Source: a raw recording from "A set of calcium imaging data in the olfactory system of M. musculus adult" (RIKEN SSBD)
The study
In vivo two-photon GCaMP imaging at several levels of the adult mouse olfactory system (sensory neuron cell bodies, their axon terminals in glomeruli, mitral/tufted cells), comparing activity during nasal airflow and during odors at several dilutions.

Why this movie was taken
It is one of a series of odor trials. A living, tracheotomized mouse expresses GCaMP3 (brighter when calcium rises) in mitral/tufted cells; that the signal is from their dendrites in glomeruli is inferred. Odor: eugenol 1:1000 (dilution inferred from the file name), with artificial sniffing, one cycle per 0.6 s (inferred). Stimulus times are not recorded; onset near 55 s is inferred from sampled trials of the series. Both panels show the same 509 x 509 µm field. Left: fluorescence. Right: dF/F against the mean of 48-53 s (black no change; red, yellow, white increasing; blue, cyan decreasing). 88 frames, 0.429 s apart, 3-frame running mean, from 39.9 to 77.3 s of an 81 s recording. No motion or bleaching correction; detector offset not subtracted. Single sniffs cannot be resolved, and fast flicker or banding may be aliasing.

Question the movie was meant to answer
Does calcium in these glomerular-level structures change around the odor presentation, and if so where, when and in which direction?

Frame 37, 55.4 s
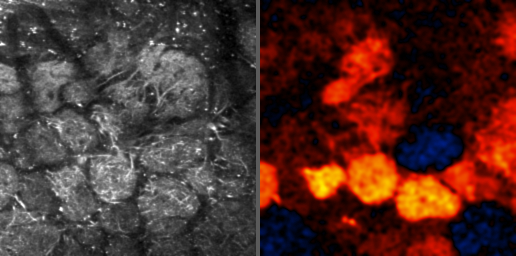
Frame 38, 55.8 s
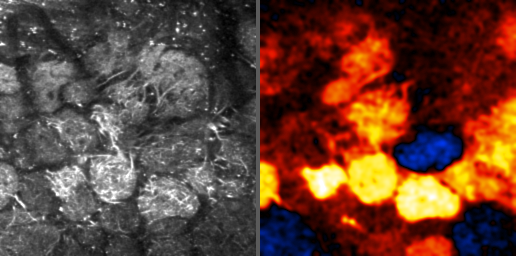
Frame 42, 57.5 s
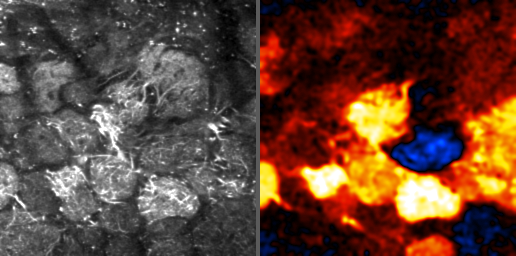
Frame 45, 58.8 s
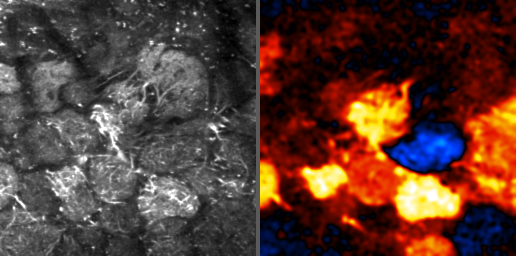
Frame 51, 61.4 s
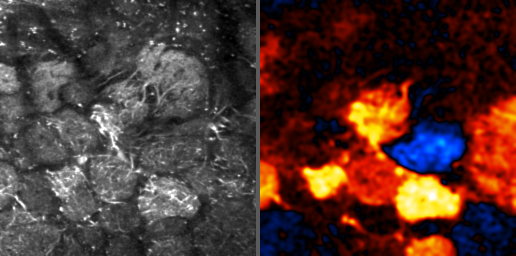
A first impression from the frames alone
Strong, sharply bordered suppression that plateaus and removes most of the sniff rhythm. Seen: the oval drops at 55.4 s, sinks to about 22% by 58.8 s, holds near 25% while its neighbours fade, and recovers only over about 2 s after 67.4 s. Notes report its rhythm at about a third of pre-odor size during odor, returning later. Established: short-axon and periglomerular cells can inhibit other glomeruli. Inference: the drop without matching growth in nearby excitation, and the lost rhythm, fit reduced airflow-driven sensory input (possibly the odor antagonizing or inhibiting its receptors) as well as shunting inhibition.

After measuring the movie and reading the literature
Eugenol dims one airflow-driven glomerulus and retimes its rhythm
In three of three trials of one odor in one field, one rhythmically active unit of the mouse olfactory bulb lost about a quarter to a third of its calcium signal while several neighbors brightened, and its breathing-linked rhythm was about halved and changed timing rather than disappearing; the cause is untested.

First, what cannot be tested here: mechanism. The movie shows calcium in the receiving dendrites only; there is no axon-terminal movie, no GABA block and no odor-free control. The count is one glomerulus, one odor, three trials.

Airflow alone drives some glomeruli at the sniff rhythm. The filament-rich oval is the strongest such glomerulus in this field, with a line at 0.663 Hz, where a 0.6 s sniff aliases at this frame rate.

Seen: when eugenol arrives the oval dims, in 3 of 3 trials (-30, -27, -23%). Measured from its own filament pattern, free of glow from bright neighbors, the fall is -41 to -45%. The dark patch follows the glomerular outline, filaments stay in register and drift is negligible. It deepens over seconds, partly because neighbor glow fades, and is gone about 2 s after odor offset.

Seen, and correcting the first reader: the rhythm is about halved (0.49-0.52 raw, 0.53-0.63 haze-free), not mostly removed, and the rest shifts by about one radian in aliased phase. Only 0.15-0.30 remains at the original phase.

Could processing make this? The 3-frame mean weakens the sniff line, but equally at all times; a synthetic constant rhythm with the same slow drop returns a ratio of 1.02 and almost no phase change. Scattered light is the more serious risk, since the oval's odor phase lies near that of the excited neighbor below; yet the haze-free signal shows the same change. Aliasing does prevent reading true sniff timing.

Against a unique effect: three other rhythmic glomeruli also dim haze-free, the lower-right by 22-25% and the lower-left and left by 6-11%; lower-right and left also lose rhythm. Two others change little. The phase shift is opposite in two glomeruli, absent in two, and the same in two excited ones. I withdraw my earlier wider wording.

Explanation, inferred: lower excitatory drive, at receptor neurons or external tufted cells (0.5), or inhibition from other glomeruli (0.42). Joint loss of mean and rhythm, and suppression deepening while measured excitation falls by about a third, lean to the first; several glomeruli dimming together, and the phase shift, lean to the second. A simple shunt or an airflow fault fits poorly.

The nearest paper I opened, PMC8059884, reports odor suppression of mitral/tufted glomeruli, usually with less glutamate. What is left is the halved and retimed airflow rhythm inside one suppressed glomerulus. The source, probably Iwata et al. 2017, could not be read; its Figure S4 probably includes this trial, and phase change is probably its subject. Modest interest.

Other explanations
1. Inhibition from other glomeruli via periglomerular/short-axon cells, about 0.42 (raised after). For: weaker dimming in three other rhythmic glomeruli; onset with neighbors' excitation; phase-dependent inhibition could halve and shift a rhythm; strong lateral inhibition is sparse and from unorganized glomeruli (PMC6367436). Against: suppression grows while measured excitation falls from about +230% to +150%, though slow inhibition or unseen glomeruli could do that; two rhythmic glomeruli, p204 and lower-middle, change only -6 to +4% haze-free. 
2. Pure divisive shunt or equal inhibition everywhere, about 0.03: against the phase shift and the unequal effects.
3. Changed airflow or valve timing at odor onset, about 0.05. For: two or three other rhythmic glomeruli lose rhythm too. Against: p204 and lower-middle keep 0.64-1.03 of theirs with little phase change.
4. Focus, drift, bleaching, display scaling, <0.02 (see observation).
5. Residual rhythm is mainly scattered light: about 0.07. Note against my reading: the oval's odor phase lies near that of the excited neighbor below (-2.4 vs -2.1, 0.0 vs 0.3, -3.0 vs -3.1 rad). But the haze-free filament signal and bright-minus-dim pixels show the same half amplitude and shift in 3 of 3, and the shift is no larger on the side facing that neighbor.
6. M/T subsets of different phase mixed in the ROI: not excluded.

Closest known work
Nearest opened: PMC8059884 (passages plus a long section): suppressive M/T glomerular calcium with reduced glutamate; 1.8% of glomerulus-odor pairs anesthetized, 21% awake. Same: odor-evoked glomerular M/T suppression. Differs: glutamate measured; the read passages do not follow an airflow rhythm inside a suppressed glomerulus. Left as new: a halved, retimed airflow rhythm in one suppressed glomerulus. 
PMC11908152 (opened, passages): M/T glomeruli suppressed by odor, suppression growing with excitation; awake, no rhythm. 
PMC6597857 (opened, passages): artificial inhalation, suppression of M/T cells, some to clean air; cites Kollo 2014, Economo 2016, Diaz-Quesada 2018 for suppression in about a third of M/T cells. 
PMC7335155 (opened, passages): antagonism and inhibitory responses in receptor neurons; input level. 
PMC6367436 (opened, passages): sparse strong lateral inhibition, related to respiration phase. 
PMC13116878 (opened, passages): glomerulus-specific basal activity, partly airflow driven, permitting inhibited glomeruli. 
PMC3610170, PMC7073388 (opened, passages): no matching result in what I read. 
Not openable: Iwata 2017, Inagaki 2020, Economo 2016.

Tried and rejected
Drift, focus, duplicates, saturation as cause: rejected. Rhythm lost: rejected. Glow as the source of the residual rhythm: mostly rejected. 'Only the oval is suppressed' and 'other rhythmic glomeruli keep their rhythm', as I first wrote: withdrawn; lower-right and left do not keep theirs. 'Retimed opposite to the others': withdrawn, narrowed to two glomeruli. Regression on weak tissue gave unstable coefficients (-0.7 to -2.3) and is not used. Pixel correlation r = -0.85 was computed in selected pixels dominated by the oval and is not used. Percentages assume gamma 0.8 and an unknown black level; within-movie amplitude ratios and phases do not depend on that offset.

